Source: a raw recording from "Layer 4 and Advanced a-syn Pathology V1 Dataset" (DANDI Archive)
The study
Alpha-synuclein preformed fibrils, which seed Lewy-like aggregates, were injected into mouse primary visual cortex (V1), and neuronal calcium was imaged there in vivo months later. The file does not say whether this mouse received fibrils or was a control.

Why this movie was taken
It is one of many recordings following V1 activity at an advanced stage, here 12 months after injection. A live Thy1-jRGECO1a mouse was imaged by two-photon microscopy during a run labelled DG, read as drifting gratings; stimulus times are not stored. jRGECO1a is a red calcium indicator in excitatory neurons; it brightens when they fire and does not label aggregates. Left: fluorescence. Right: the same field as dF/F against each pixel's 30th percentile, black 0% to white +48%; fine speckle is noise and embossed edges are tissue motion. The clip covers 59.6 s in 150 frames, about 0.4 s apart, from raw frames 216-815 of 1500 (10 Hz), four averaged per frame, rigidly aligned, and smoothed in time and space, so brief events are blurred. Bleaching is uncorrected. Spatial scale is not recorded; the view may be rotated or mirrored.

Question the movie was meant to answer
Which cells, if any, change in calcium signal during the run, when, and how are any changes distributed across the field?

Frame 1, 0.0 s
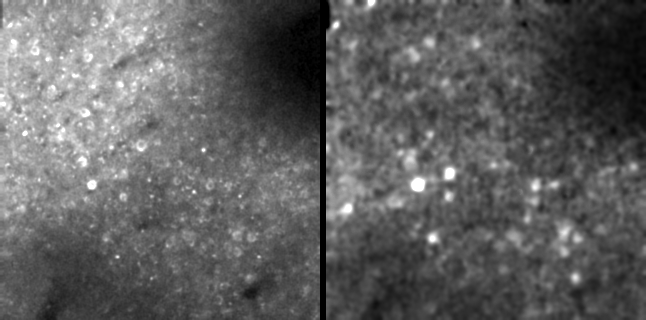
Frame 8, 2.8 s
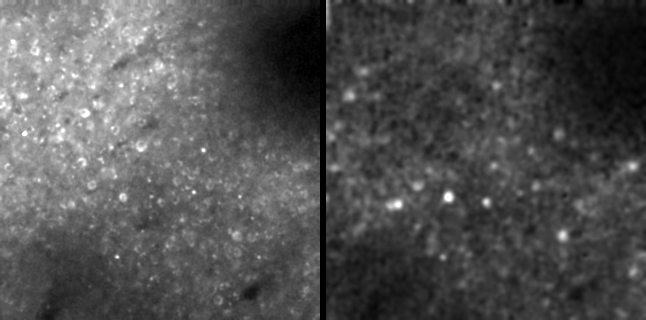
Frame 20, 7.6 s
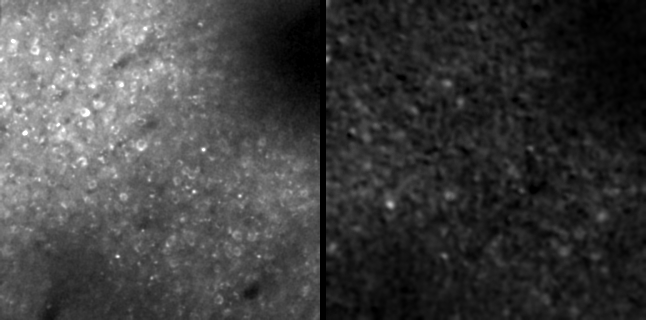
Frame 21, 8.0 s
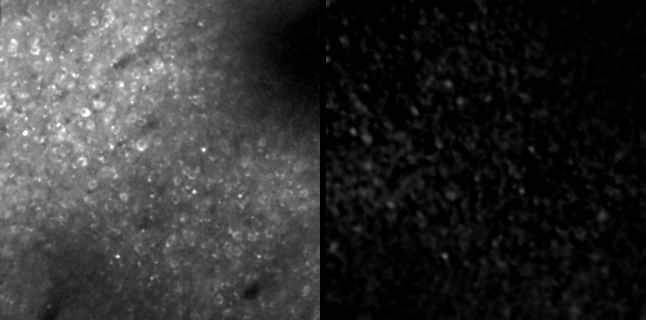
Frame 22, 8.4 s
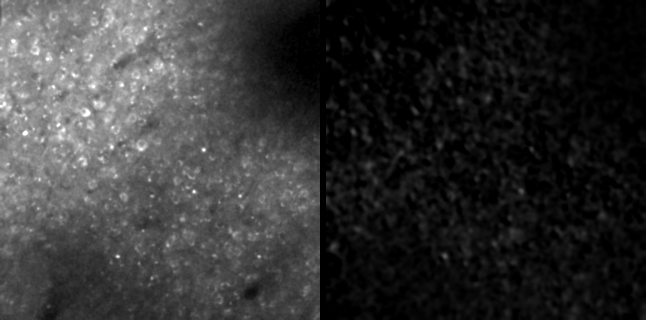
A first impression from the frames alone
The large ensemble fires when a neuropil lull is due, and that lull is missing. Seen: deep lulls fall near multiples of 4 s (8, 16, 20, 24, 28, 36, 40, 48, 52, 56 s), but none occurs at 4 s or 44 s. The two large recruitments fall at 0.0-2.0 s and about 43.2-44.4 s, close to the expected lull phase and 11 cycles apart. The notes explain the repeat as the same grating returning, but most raised phases follow the lulls instead. Inference: the group may mark a different trial event, such as a blank, a long-latency offset response or an arousal event that cancels the lull, rather than an ordinary grating response. With only two events and the first cut by the clip start, chance is possible.

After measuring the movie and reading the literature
Cell group lights up when the brain shifts
In this one-minute clip an overlapping group of visual-cortex cells lit up twice, both times while the imaged tissue was displaced, which fits a movement or arousal episode better than a particular step of the 4-second stimulus cycle.

The needed test, locking to stimulus, running or pupil, cannot be run: no such logs exist and only 600 of 1500 frames are here. What follows is association.

The field dims about every 4 s. The spectrum peaks at 0.25 Hz here and near it in 3 of 4 other grating runs, but not in the spontaneous run. The dip scales with brightness, so it is not added screen light. Two recruitments are real: 25-30 and 15-23 of 124 cells, 16 shared, pattern correlation 0.71. The 44 s lull is absent, also far from the ensemble.

The proposed link between burst and lull phase fails. The first burst is over by 4 s, and the weak lull at 32 s has no burst. Peaks are about 42 s apart, or 10.5 cycles, so the bursts sit at roughly opposite phases. The first onset is cut off.

Tissue displacement fits better. Alignment replicates rows at the frame edge when tissue has moved, and the 14 most affected frames at the top edge are exactly 0.0-2.8 and 42.4-44.4 s. That is 2 of 2 bursts; r=0.94 with ensemble brightness, but effectively n=2. Non-member cells go the other way, r=-0.58. Displaced frames carry more active cells clearly in 434 and 553, as a trend in 618, and not in 540, which has almost no active cells.

Focus change deserves care. Event 1 has some darkened pixels, and stable cells lose 7% contrast in event 2. Yet the dark pixels hug brightened cells, as background subtraction would produce, and in the raw ratio nothing falls below 0.85 while 1079 and 728 pixels rise above 1.15. Ring-shaped members brighten in place, with staggered onsets.

Limits: in the one same-field movie the ensemble did not return, with displacement or in any of 15 cycles. This argues against a simple recurring grating and equally against the group being a fixed movement ensemble. Nor does movement reliably remove the lull: weak lulls are 4 of 10 with displacement and 7 of 46 without. So the missing lull stays unexplained.

Movement-linked recruitment of V1 excitatory cells during gratings is known (PMC5030095), with locomotion-correlated cells in V1 ensemble work (PMC8376248) and focus shifts as a known confound (PMC7318612). No source paper was found. Fibril status is unknown, so nothing bears on pathology. Displacement during bursts is seen; movement or arousal as the cause is inferred, at about 65%.

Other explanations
1. Same grating returning, possibly gated by state: about 15%. For: overlapping cells; stimulus identity is unknown and order may be random. Against: about 10.5-cycle spacing, no recurrence in 15 cycles of the same field, 2 of 2 match to displacement.
2. Focus change bringing cells into plane: about 10% as main cause; a small contribution is likely. For: displacement exists; in event 2, 124 stable bright cells drop to 0.93 contrast and 19% fall below 0.85 (controls 0-7%); event 1 has 101 pixels below -0.1 (controls 0) and masked static correlation of 0.947 (controls 0.950-0.964). Against: event 2 masked correlation 0.957 and 0 pixels below -0.1; members already visible as rings brighten in place; 978 of 1056 dark pixels in event 1 and 131 of 137 in event 2 lie within 16 px of a brightened cell, as the local-background subtraction would produce, and in the raw ratio no pixel falls below 0.85 while 1079 and 728 rise above 1.15; onsets stagger 42.0-44.0 s.
3. Blank, omitted or long-latency offset event at the lull phase (the reader's options): about 5%. For: the 44 s lull is absent. Against: opposite phases; weak lull at 32 s without ensemble.
4. Chance reactivation unrelated to movement: about 5%; two bouts cannot exclude it.

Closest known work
Nearest: PMC5030095 (opened by keyword): 47% of L2/3 excitatory V1 neurons significantly locomotion-responsive during visual stimulation. Same: a movement-linked subset during gratings. Differs: running measured, GCaMP6f. Left as new: only one example in an old Thy1-jRGECO1a mouse with movement inferred from displacement; no new principle.
PMC8376248 (opened by keyword): V1 ensembles in evoked and spontaneous activity, single neurons positively or negatively correlated with locomotion. Differs: tracked over days.
PMC7318612 (opened by keyword): locomotion shifts focus and alters apparent brightness in V1; the artefact rival. Differs: small synapses rather than somata.
PMC8643497 (opened by keyword): striatal PFFs raise S1 activity, synchrony and whisking responses. Differs: area, injection site; this mouse's treatment is unknown.
PMC5519560 (opened by keyword): coherent grating-driven V1 neuropil; likely source of the rhythm.
PMC6181368 (opened by keyword): Thy1-jRGECO1a half-decay 110-180 ms, so 1.2-3.2 s signals are not just slow indicator decay, though the movie's temporal smoothing adds about a second.

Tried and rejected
Screen light leak: lull scales with brightness. Event cells as noise: few or no such pixels in control windows. Shared stimulus order across the two runs of mouse 1223: lull depths r=0.23, p=0.25; no clear diagonal in trial patterns. Ensemble repeat in 618: similarity reached 0.74 but at most 4 of 9 members were active together. Residual sub-pixel shifts did not mark the events; edge rows did. 618 displaced-frame count: p=0.007 with hand-picked top-edge bouts and a percentile baseline, but p=0.07 with an automatic all-edge rule and median baseline; I treat it as a trend. Weak-lull counts depend on the phase used (2-3 of 14 in 620, 3-7 of 14 in 618).
Processing: four-frame averaging and 1-2-1 smoothing blur timing by about a second and cannot make a 42 s interval. Rigid alignment makes the edge rows that I use as the displacement measure; it could be misled by bright cells, but residual shifts stayed within about 0.5 px. The 60-s excerpt cuts the first onset and hides other recurrences. The 30th-percentile display plus bleaching exaggerates early brightness in the right panel; my cell traces use local contrast of the left panel.

